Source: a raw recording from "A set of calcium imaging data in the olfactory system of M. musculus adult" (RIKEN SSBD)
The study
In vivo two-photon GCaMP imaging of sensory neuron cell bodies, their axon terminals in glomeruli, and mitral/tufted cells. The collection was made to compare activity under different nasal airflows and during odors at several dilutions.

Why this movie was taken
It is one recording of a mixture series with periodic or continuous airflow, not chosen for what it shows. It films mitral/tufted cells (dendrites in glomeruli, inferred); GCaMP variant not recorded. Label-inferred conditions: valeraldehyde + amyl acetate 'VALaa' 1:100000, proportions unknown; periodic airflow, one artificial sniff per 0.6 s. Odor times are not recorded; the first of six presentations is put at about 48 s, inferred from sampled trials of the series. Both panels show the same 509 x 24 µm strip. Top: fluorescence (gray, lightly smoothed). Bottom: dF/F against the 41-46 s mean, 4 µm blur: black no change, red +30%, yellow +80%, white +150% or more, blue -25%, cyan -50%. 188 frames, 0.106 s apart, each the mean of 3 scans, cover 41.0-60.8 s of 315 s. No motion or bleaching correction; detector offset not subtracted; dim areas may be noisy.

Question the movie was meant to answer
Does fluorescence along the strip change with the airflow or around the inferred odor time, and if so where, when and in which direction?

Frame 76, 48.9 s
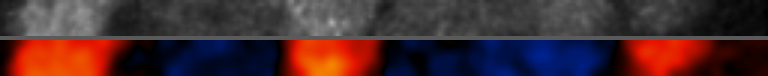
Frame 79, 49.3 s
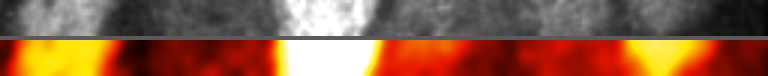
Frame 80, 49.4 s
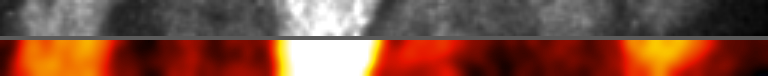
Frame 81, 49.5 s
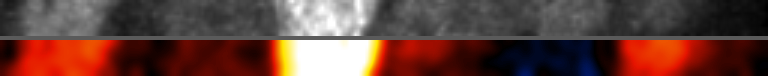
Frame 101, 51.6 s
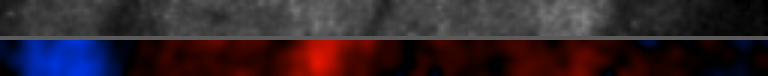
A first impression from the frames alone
Undershoot appears only in the glomerulus that had both strong airflow drive and strong odor excitation. Seen: the end glomerulus (pre-odor swing about ±11%, odor peak about +90-105%) falls to about -20%. The dim-end responder had a similar odor peak but hardly any sniff swing, and returns to near baseline. The middle responder had the largest peak and a smaller swing, and does not undershoot. The patch bordering the dim end swung as widely as the end glomerulus but was only weakly odor-driven, and it keeps its rhythm. Inference: suppression may need the same sensory axons to carry both signals, as if odor adapts or presynaptically silences the mechanically driven input. Broad lateral inhibition should also have reached the bordering patch. Each combination is represented by one domain, and unsubtracted detector offset mutes ratios in the dim end.

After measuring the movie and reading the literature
Odor briefly mutes one glomerulus's response to airflow
In one smell-relay cluster of one mouse, a brief odor was followed by seconds of below-resting brightness and a much weaker sniff rhythm, in both of two pulsed-airflow recordings and only faintly in two continuous-airflow recordings; the cause was not tested.

What causes the effect, and whether it follows a general rule, could not be tested: the strip has one suitable glomerulus, only output dendrites are filmed, and each movie contains one odor presentation.

What is seen is firm. Before odor, the end glomerulus brightens with each 0.6 s artificial sniff (amplitude 0.117). Two odor sniffs raise it by up to 93%. It then falls below baseline, averaging -0.196 over two seconds, against pre-odor means within about 2%. Its sniff rhythm shrinks to 25%, while the equally rhythmic bordering patch keeps 97%. The dip follows the glomerulus's outline without image shift, and mean and rhythm recover over seconds.

It repeats with the other mixture under pulsed airflow (-0.169, rhythm 27%): 2 of 2 movies, one glomerulus. Under continuous airflow, 0 of 2 movies show the deep dip, although the odor peak is as high (1.05); the lowest two-second means are only -0.030 and -0.045, small but outside the pre-odor range. The likeliest reading, about 60%, is loss of activity that pulsed airflow had supplied. Against a pure version, the dip reaches below the estimated continuous-airflow level.

Specificity is imperfect. The dim-end responder also lost rhythm in the main movie (59%) but not in movie 14 (104%); the middle responder lost it in movie 14 (37%) but not in main (117%). Neither undershot. In movie 14 the bordering patch and the patch beside it dipped slightly, -0.042 and -0.029.

The reader's rule, strong airflow drive plus strong odor excitation, is neither established nor refuted. The border dipped only when its odor response was larger, which fits; but the dip was small for a full swing and an odor peak of 0.67. Subtracting the display floor leaves the dim end without undershoot and enlarges its swing, but much of that swing may be light from the border. The middle responder is clipped and decays slowly, so it cannot test the rule.

Adaptation or silencing of this glomerulus's sensory axons and inhibition of its dendrites both remain open. Broad inhibition is unlikely.

Three-scan averaging samples each sniff nearly six times and is shared by all regions, and dF/F scaling cannot change relative rhythm, so neither could produce the result. The 20 s excerpt hides full recovery and the other five presentations.

The nearest opened paper, PMC8059884, reports excitation with suppression in 3.5% of glomerulus-odor pairs, usually with reduced glutamate. What is left as new is the link to the glomerulus's own airflow rhythm and the continuous-airflow contrast. The probable source paper, Iwata 2017, was not read.

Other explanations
(1) Inhibition confined to this glomerulus's dendrites, about 30%. For: output dendrites imaged, seconds-long. Against, not decisive: equal odor peak under continuous flow leaves little dip, though calcium cannot fall far if resting activity is low there. (2) Odor-wide damping of every strongly excited glomerulus, strongest here, about 15%. For: partial rhythm loss in the dim responder (main) and middle responder (movie 14). Against: each in only 1 of 2 movies, without mean undershoot. (3) Broad lateral inhibition, under 10%: the border keeps its rhythm 2 of 2 and its mean in main, but it and its neighbour dip slightly in movie 14. (4) Lingering odor acting as receptor inhibitor, about 10%, untestable without single odors. (5) Motion, focus, bleaching, saturation, about 1%: sharp glomerular outline, shift 0.1 px or less, recovery, repeat. (6) Airflow failure, under 2%: border keeps amplitude and phase. (7) Return to the continuous-airflow level: end/gap ratio 1.60 and 1.43 pre-odor, 1.07 and 1.02 in the dip, 1.25 and 1.26 under continuous flow, so it goes below that level, which counts against pure removal of pulsed drive; recording gain and active references make this weak.

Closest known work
NEAREST OPENED: PMC8059884 (passages): glutamate and calcium imaging on mitral/tufted dendrites; biphasic excited-and-suppressed responses in 26 of 748 glomerulus-odor pairs (3.5%), suppressed calcium nearly always matched by reduced glutamate, perhaps from sensory adaptation, receptor inhibition or lost external tufted drive. Same: excitation plus suppression of ongoing activity in a glomerulus. Left as new: loss of the pre-odor airflow rhythm in the same glomerulus and near absence under continuous airflow. PMC8474650 (passages): output glomeruli with off-activity followed by suppression, 2 of 500; no airflow comparison in passages read. PMC13116878 (passages): airflow-driven, glomerulus-specific basal activity; no post-odor dip in passages read. PMC6597857 (passages): inhalation-linked suppression whose detection depends on baseline activity. PMC4585128 (passages): habituation after 30 s odor, attributed to reduced peripheral input. PMC7335155 (passages): antagonism in sensory neurons. PMC5719977 (passages): adaptation to background odor. Not opened: Iwata 2017, Lecoq 2009, Inagaki 2020.

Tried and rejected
Rejected: motion or focus shift, colour decoding error (grey panel agrees), slow-baseline fitting as the cause of the end rhythm loss (cubic fit), airflow failure, offset hiding a dim-end undershoot (none after correction). Withdrawn from my first version: that the dim responder's swing is clearly a display effect (border light may supply much of it), and that neighbours keep their rhythm without exception. Across columns undershoot correlates modestly with sniff amplitude (-0.47, -0.56) and less with sniff times odor (-0.22, -0.32); the middle responder's tail and clipping bias this. A check returned nothing and was rerun as 17. Not possible: other five presentations, axon imaging, single odors.

